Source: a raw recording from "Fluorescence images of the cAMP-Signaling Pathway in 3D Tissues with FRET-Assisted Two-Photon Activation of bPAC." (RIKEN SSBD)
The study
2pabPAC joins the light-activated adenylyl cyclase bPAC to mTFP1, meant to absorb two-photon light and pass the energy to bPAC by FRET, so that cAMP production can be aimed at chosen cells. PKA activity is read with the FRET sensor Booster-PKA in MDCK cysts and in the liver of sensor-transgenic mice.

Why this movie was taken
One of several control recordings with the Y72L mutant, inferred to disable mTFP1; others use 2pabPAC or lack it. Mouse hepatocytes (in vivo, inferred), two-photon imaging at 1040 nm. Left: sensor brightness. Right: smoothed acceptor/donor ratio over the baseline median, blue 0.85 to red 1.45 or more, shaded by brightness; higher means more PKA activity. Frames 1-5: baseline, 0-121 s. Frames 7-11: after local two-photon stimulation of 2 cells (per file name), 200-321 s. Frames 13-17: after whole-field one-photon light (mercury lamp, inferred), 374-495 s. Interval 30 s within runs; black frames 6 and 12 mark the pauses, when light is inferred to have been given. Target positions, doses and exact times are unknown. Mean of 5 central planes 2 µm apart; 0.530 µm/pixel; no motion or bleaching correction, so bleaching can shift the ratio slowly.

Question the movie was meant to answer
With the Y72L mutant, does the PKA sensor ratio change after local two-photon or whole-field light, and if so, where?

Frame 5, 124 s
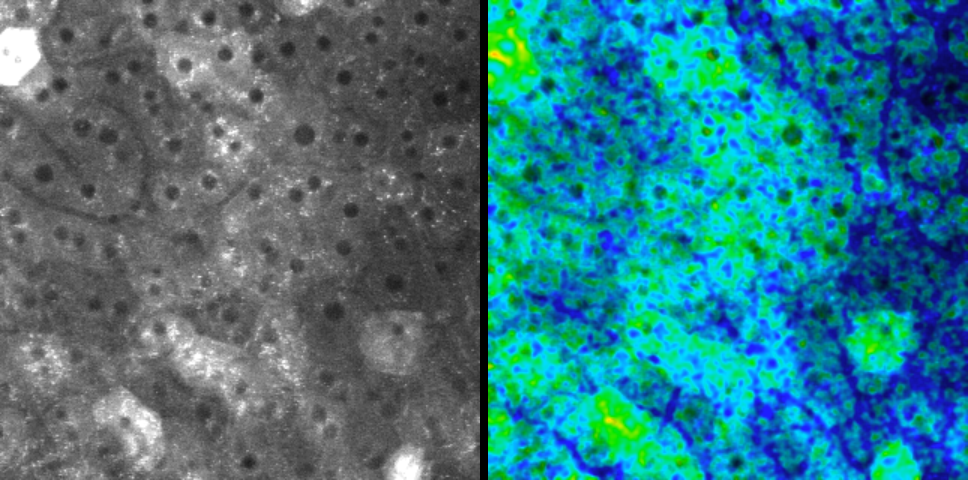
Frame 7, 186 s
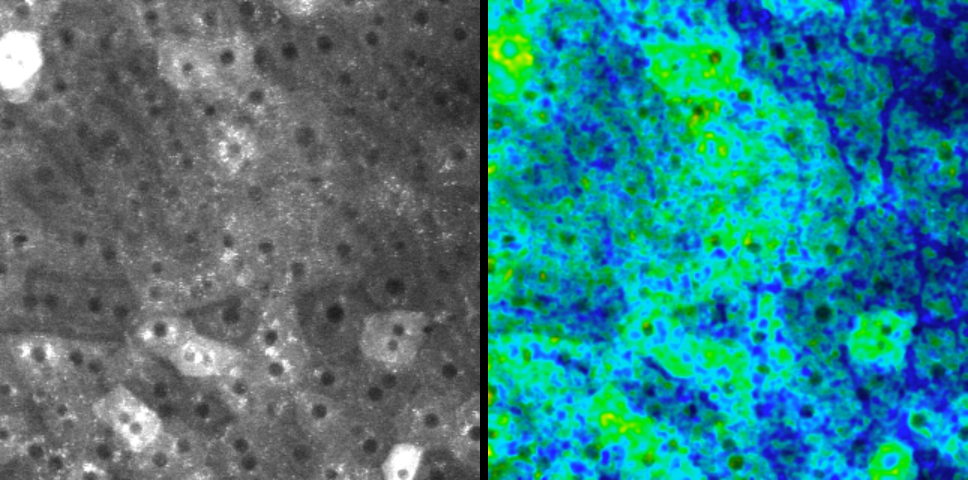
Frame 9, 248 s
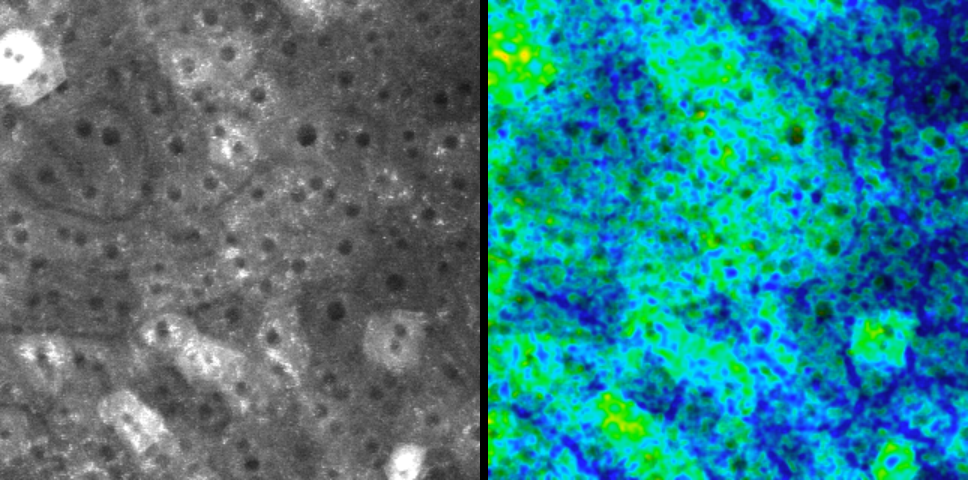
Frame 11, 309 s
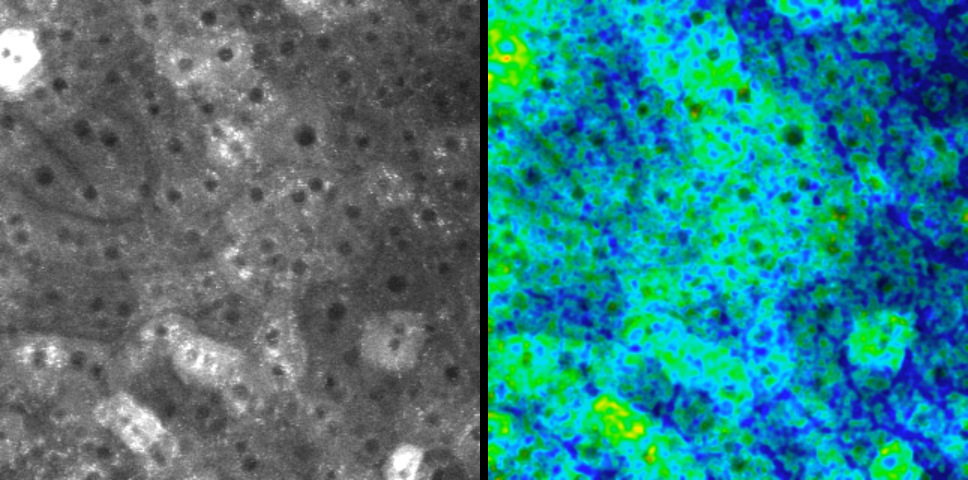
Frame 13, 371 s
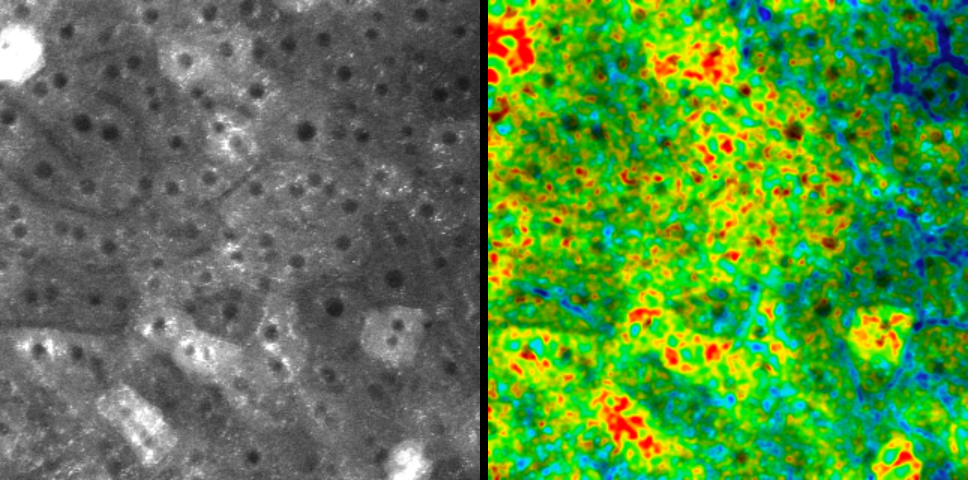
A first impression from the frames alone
Weak, transient PKA rise after local two-photon light despite the Y72L mutation. Seen: the ratio rises through the cytoplasm of one patch in the first frame after the pause, is already lower in frame 8, and is close to baseline by frame 11. The rest of the tissue barely changes, and no baseline layer shows such a patch. Known: bPAC makes cAMP when excited and switches off in the dark. Inference: Y72L leaves some energy transfer, or bPAC absorbs some two-photon light itself. The patch is wider than two cells, so cAMP may have passed through gap junctions or out-of-focus light may have reached neighbours. If real, this control is not a true zero and sets a floor for the size of the FRET-assisted effect. The patch is off-centre, the targets are unknown, and it occurs in one run.

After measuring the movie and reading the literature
Faint local response in one control recording
In one of four liver recordings made with a light-activated enzyme whose two-photon antenna was meant to be disabled, a small patch of cells showed a faint signal rise, first seen after the pause when aimed laser light was probably given, and it largely faded within about two minutes; the cause is untested.

The Y72L control asks whether aimed two-photon light can still switch on bPAC when its antenna is, by inference, disabled. The decisive tests (target coordinates, light timing, cyclase-dead protein, several bPAC-free runs) cannot be made with these files, so what follows establishes an event, not its cause.

The event is there. In the first frame after the pause one compact patch near the top of the central band stands 0.060 above distant tissue, then falls to 0.038, 0.022, 0.020 and 0.008, against a baseline scatter of 0.0046. A mask of the same shape never exceeds 0.018 anywhere in this movie's five baseline frames, and the rise holds against each baseline frame separately. The patch is about 61 um across, wider than the two named targets. Focus-matched subtraction, equally bright tissue and brightness all argue against a simple artefact. The movie averages five central planes, so mixing of depths cannot be excluded completely.

It occurs in 1 of 4 Y72L movies. In two others a planted patch half as strong is always recovered, and nothing is seen. These negatives count against a general leak. They are weakened, not removed, by pauses of about 280 s, against 79 s here (record): a response with a half-time near 45 s could have ended, if light came early. The third Y72L movie rises broadly in frames 7-8, but it moves and already shows a 0.040 excursion before any light, so regional changes without stimulation are a live alternative.

Intact 2pabPAC gives a much stronger patch that also peaks in the first frame and decays. The Y72L patch is 19-29% of it by two measures, across different mice, doses and target numbers, and fades about twice as fast. The single no-2pabPAC movie, imaged after a similar pause, shows no patch although one would have been detected. That disfavours sensor photophysics and, with only one movie, weakly disfavours laser stress. Paracrine PKA activation around a stimulated cell is documented with this sensor in culture.

I judge weak local activation of the Y72L protein most likely, about 55%, ahead of laser-evoked paracrine signalling and spontaneous change. Direct flavin absorption, leftover transfer, out-of-focus light and gap-junction spread remain indistinguishable. The source paper was not found; the Figure4A file name suggests its panel may include this control. The result is a modest caveat from one run: a control that may not be perfectly silent.

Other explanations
1. Laser-evoked stress or calcium with PGE2 or another paracrine signal, ~20%. For: radial PKA activation around one calcium-stimulated cell is shown with Booster-PKA in culture (PMC11496778). Against: absent in 0 of 1 no-2pabPAC movies; no brightness sign of damage. One movie cannot exclude it.
2. Spontaneous or hormonal regional PKA change during the pause, ~18%. For: other3 baseline frame 5 reaches 0.040 with the same mask, though that field moves and changes focus. Against: at most 0.018 in the five baseline frames of the main movie, and at most 0.029 in the 20 baseline frames of the other four movies.
3. Focus, motion, projection or display artefact, ~5%. Each frame averages 5 central planes of a deeper stack, so breathing can mix depths, and display smoothing broadens edges. Against: focus-matched, brightness-matched and shifted-mask tests; the unsmoothed-mask profile is still +0.048 at 20-30 um and +0.024 at 30-40 um from the centre. Not fully excluded without the raw stack.
4. Sensor photophysics at the target, ~2%. Against: wide, fades, no brightness footprint, not seen without 2pabPAC.
Direct flavin absorption, leftover transfer, out-of-focus light and gap-junction spread cannot be separated.

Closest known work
Nearest opened: PMC11496778 (passages). Same sensor and local spread of PKA activity between cells; differs in cultured cells, calcium stimulus and PGE2, no bPAC. Left as new here: one in vivo liver instance in a Y72L control, cause untested.
PMC8522238 (passages opened): bPAC and engineered PACs raise cAMP and PKA reversibly in light; same cyclase family, but no Y72L or liver in the passages read.
PMC13360413 (opened for keywords, no match): red cAMP sensors with blue-light cyclase activation.
PMC7051981 (opened for keywords, reference-list match only): two-photon calcium actuator in T cells.
PMC8231879 (abstract only): cAMP through gap junctions in cochlear supporting cells.

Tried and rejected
Focus or motion: not supported by focus-matched subtraction. Bright-cell bias: brightness-matched tissue flat. Chance peak: same-shape masks in six movies; the one baseline excursion above 0.03 is other3 frame 5 (0.040), which weakens this. Other3 as a replicate: rise survives subtraction of frame 5 (median +0.030) but is broad, and focus jumps at frame 9. Targets from bleaching footprints: none found. Insensitivity of the negatives: rejected by planted patches in other2, other4 and no-2pabPAC (40 of 40 at +0.03). In other3 +0.03 is recovered only 6 of 40 times. In the main and intact movies planted patches compete with the real one (23 and 3 of 40 at +0.06), so the test is uninformative there. Other intact-2pabPAC movies not opened (limit of five).

